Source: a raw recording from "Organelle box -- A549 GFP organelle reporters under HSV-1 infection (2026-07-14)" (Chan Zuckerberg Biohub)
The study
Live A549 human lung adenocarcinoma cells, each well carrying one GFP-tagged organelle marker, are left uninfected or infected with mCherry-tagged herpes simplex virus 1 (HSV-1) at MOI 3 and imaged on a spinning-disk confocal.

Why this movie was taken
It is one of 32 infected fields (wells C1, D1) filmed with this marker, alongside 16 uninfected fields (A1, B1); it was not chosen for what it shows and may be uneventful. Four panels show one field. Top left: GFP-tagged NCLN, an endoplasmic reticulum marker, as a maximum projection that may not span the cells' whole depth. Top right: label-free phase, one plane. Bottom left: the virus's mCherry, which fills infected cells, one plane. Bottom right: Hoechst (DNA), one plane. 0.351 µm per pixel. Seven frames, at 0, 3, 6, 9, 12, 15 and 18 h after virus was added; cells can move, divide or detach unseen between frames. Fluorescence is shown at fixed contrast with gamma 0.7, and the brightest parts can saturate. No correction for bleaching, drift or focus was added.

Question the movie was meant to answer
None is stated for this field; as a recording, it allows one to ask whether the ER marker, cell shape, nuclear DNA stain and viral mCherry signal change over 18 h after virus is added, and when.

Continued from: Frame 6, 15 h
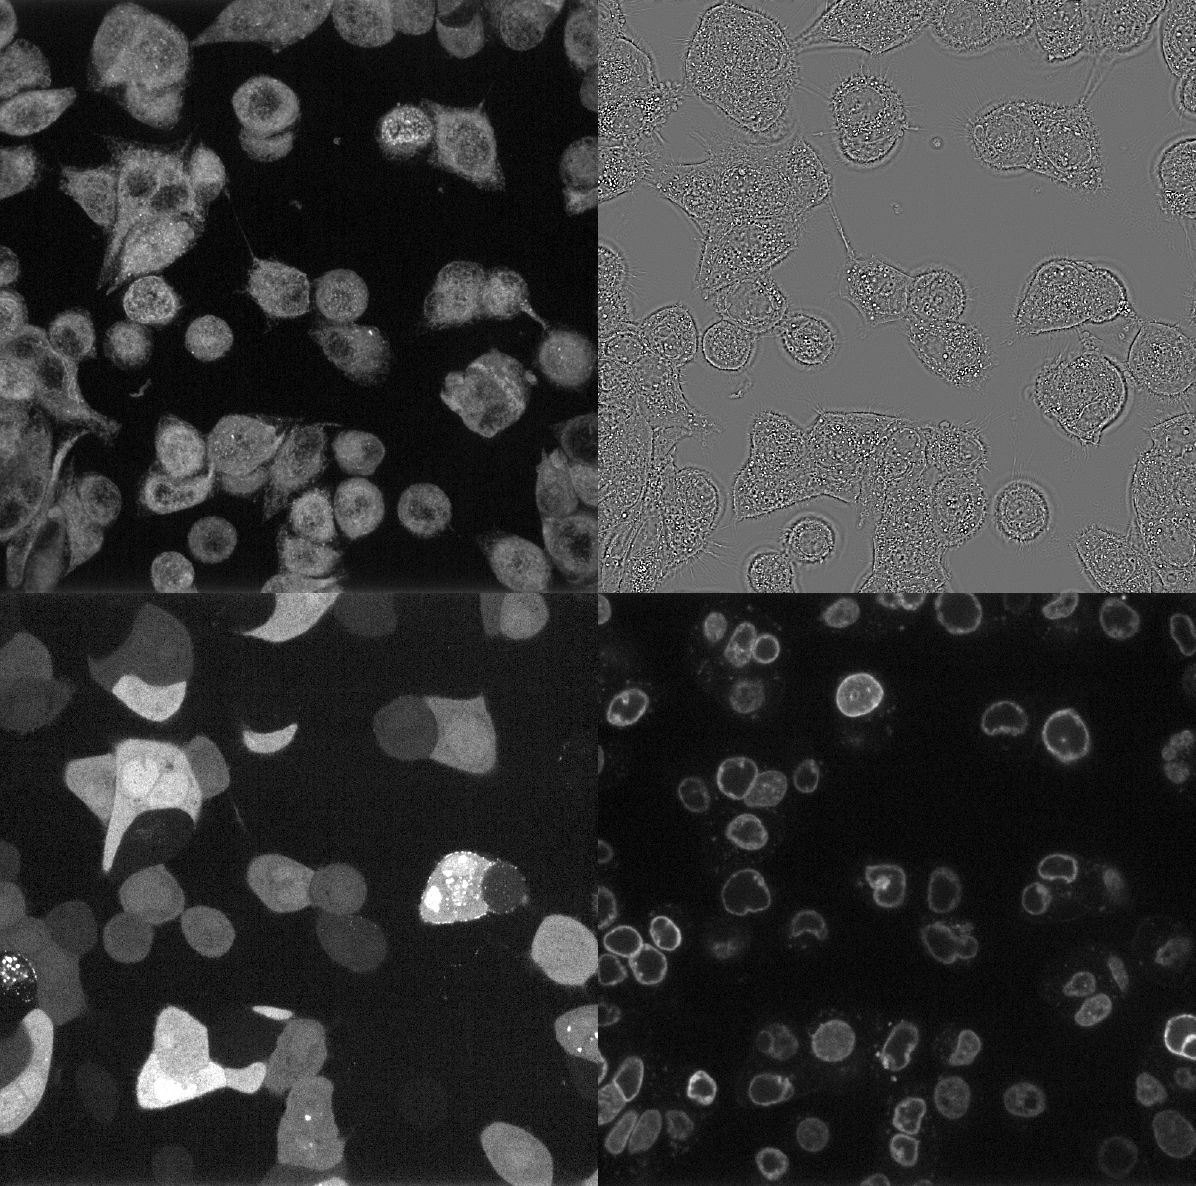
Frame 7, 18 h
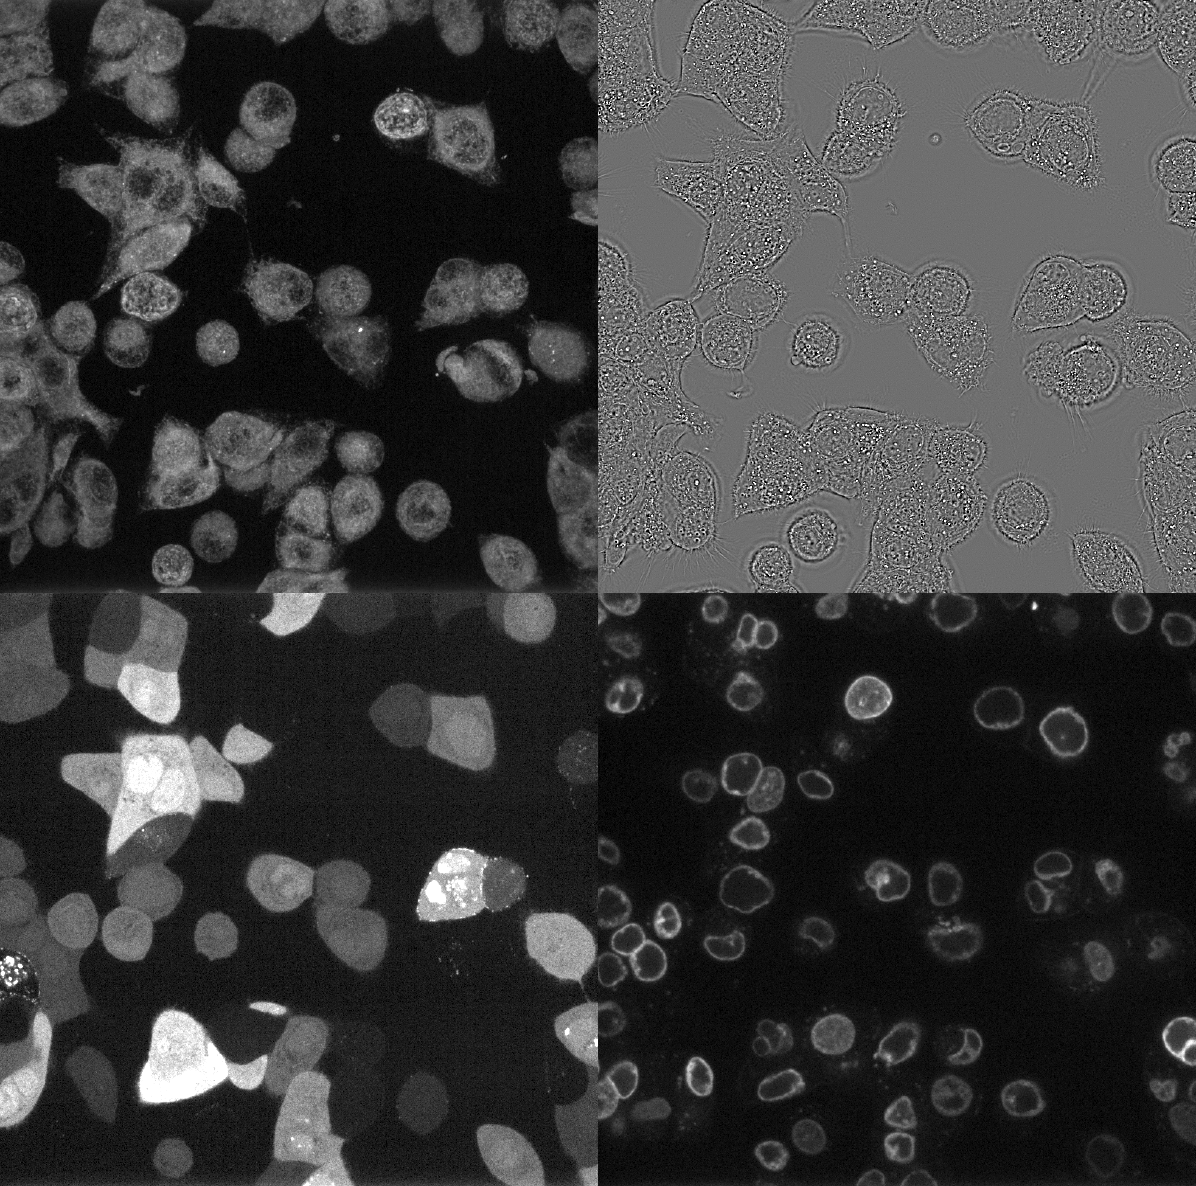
Infection is now progressing within established cells while still reaching new ones. Several previously dark or barely positive cells fill with weak mCherry, including the cell beneath the bright cluster, which also contains puncta. Inoculum and neighbour spread remain indistinguishable.

One cell hidden under its neighbour now shows more of its mCherry-filled body as the pair separates, supporting the overlap explanation. The neighbour is still negative, with textured chromatin.

The collapsed sphere's nucleus has changed from an indented cap to a large, thin Hoechst ring, probably as replication compartments expanded, though the optical section could differ. Its NCLN remains coarse, and several other rounded positive cells now have coarse, patchy NCLN over rimmed nuclei. ER reorganization late in infection is thus more plausible, but many positive cells lack it, and ER squeezed around a swollen nucleus would look similar. NCLN has also dimmed by about 45% within cells since 0 h, against 18–28% in uninfected fields. Bleaching therefore explains only part of it; viral host shutoff, which is known to destroy cellular mRNAs (PMC7925104), could contribute, as could rounded cells rising beyond the imaged depth.

In the punctate cell, the two largest masses still coincide with Hoechst-rimmed bodies, with smaller puncta between them. The probable fused cell keeps one ring-like and one textured nucleus. No widespread lysis is evident.

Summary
HSV-1 drives its genes in the host nucleus, where its replication compartments are known to push chromatin aside, while the ER builds viral glycoproteins. At 0 h the A549 cells were mostly flat, with textured nuclei and NCLN spread through the cytoplasm. By 3 h many had retracted before any mCherry appeared, two nuclei already looked emptied, and one cell had entered mitosis; its probable daughters remained tethered for hours. At 6 h about a dozen cells filled with mCherry, some with Hoechst drawn to the nuclear rim. By 9 h many more were positive, and one had probably fused with a negative neighbour. Through 18 h established cells brightened while dark ones turned positive, from late expression or spread, until roughly 85% of nuclei lay in positive cells. From 12 h several cells held more mCherry in the nucleus. By 15–18 h about two-thirds of positive nuclei were Hoechst rims or caps, probably around enlarged replication compartments. NCLN mostly stayed cytoplasmic but dimmed, becoming coarse in several rounded cells late. Many cells ended rounded, without widespread lysis.

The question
No specific question was set; the changes the recording allows one to ask about can be answered in part. Viral mCherry is undetected at 0 and 3 h, appears at 6 h and rises through 18 h; two other infected fields have their first faint cells at 3 h. Hoechst shifts to the rim in a few nuclei from 3–6 h and in most positive cells by 15–18 h; uninfected nuclei rarely show this (0–1 per field). Cells retract from 3 h: NCLN-covered area falls from about 77 to 45% of the field, while in three uninfected fields it rises, from 51–68 to 69–88%. Retraction and rounding are thus linked to virus treatment, but because mCherry-negative cells retract too, virus inside each cell, the inoculum and signals from neighbours cannot be separated. NCLN compacts with rounding and dims by about 45%, against 18–28% in uninfected fields, so bleaching is only part of it; marker loss or limited imaging depth may supply the rest.

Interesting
1. Chromatin remodelling does not scale with mCherry. Emptied nuclei precede visible mCherry in some cells, a weakly positive sphere has a complete rim at 18 h, and in the probable fused cell one nucleus is a ring while the other stays textured from 9 to 18 h despite evenly shared mCherry. Remodelling may follow viral DNA replication in each nucleus rather than the shared reporter. The mismatch is fairly certain, the fusion and the cause less so. Test by labelling viral DNA and ICP8 alongside mCherry in optical stacks, with a membrane dye to confirm fusion.

2. Some cells stay dark beside bright ones. The neighbour over one crescent-shaped infected cell remains at background with textured chromatin to 18 h. It may have escaped virus, silenced it or responded to interferon. Persistence is moderately certain. Test with viral genome FISH, interferon-response staining and JAK inhibition.

3. A cell at the field edge carries bright mCherry foci from 9 h in an otherwise dark body, and these grow by 15–18 h. They lie inside its Hoechst-rimmed nucleus, so the cell is probably infected and concentrating its own viral product there rather than engulfing material. Tagged capsid protein VP26 is known to form nuclear aggregates (PMC3432071), but which protein carries this virus's tag is not stated. The location is fairly certain, the identity unknown. Test with capsid and ICP8 staining in optical stacks.

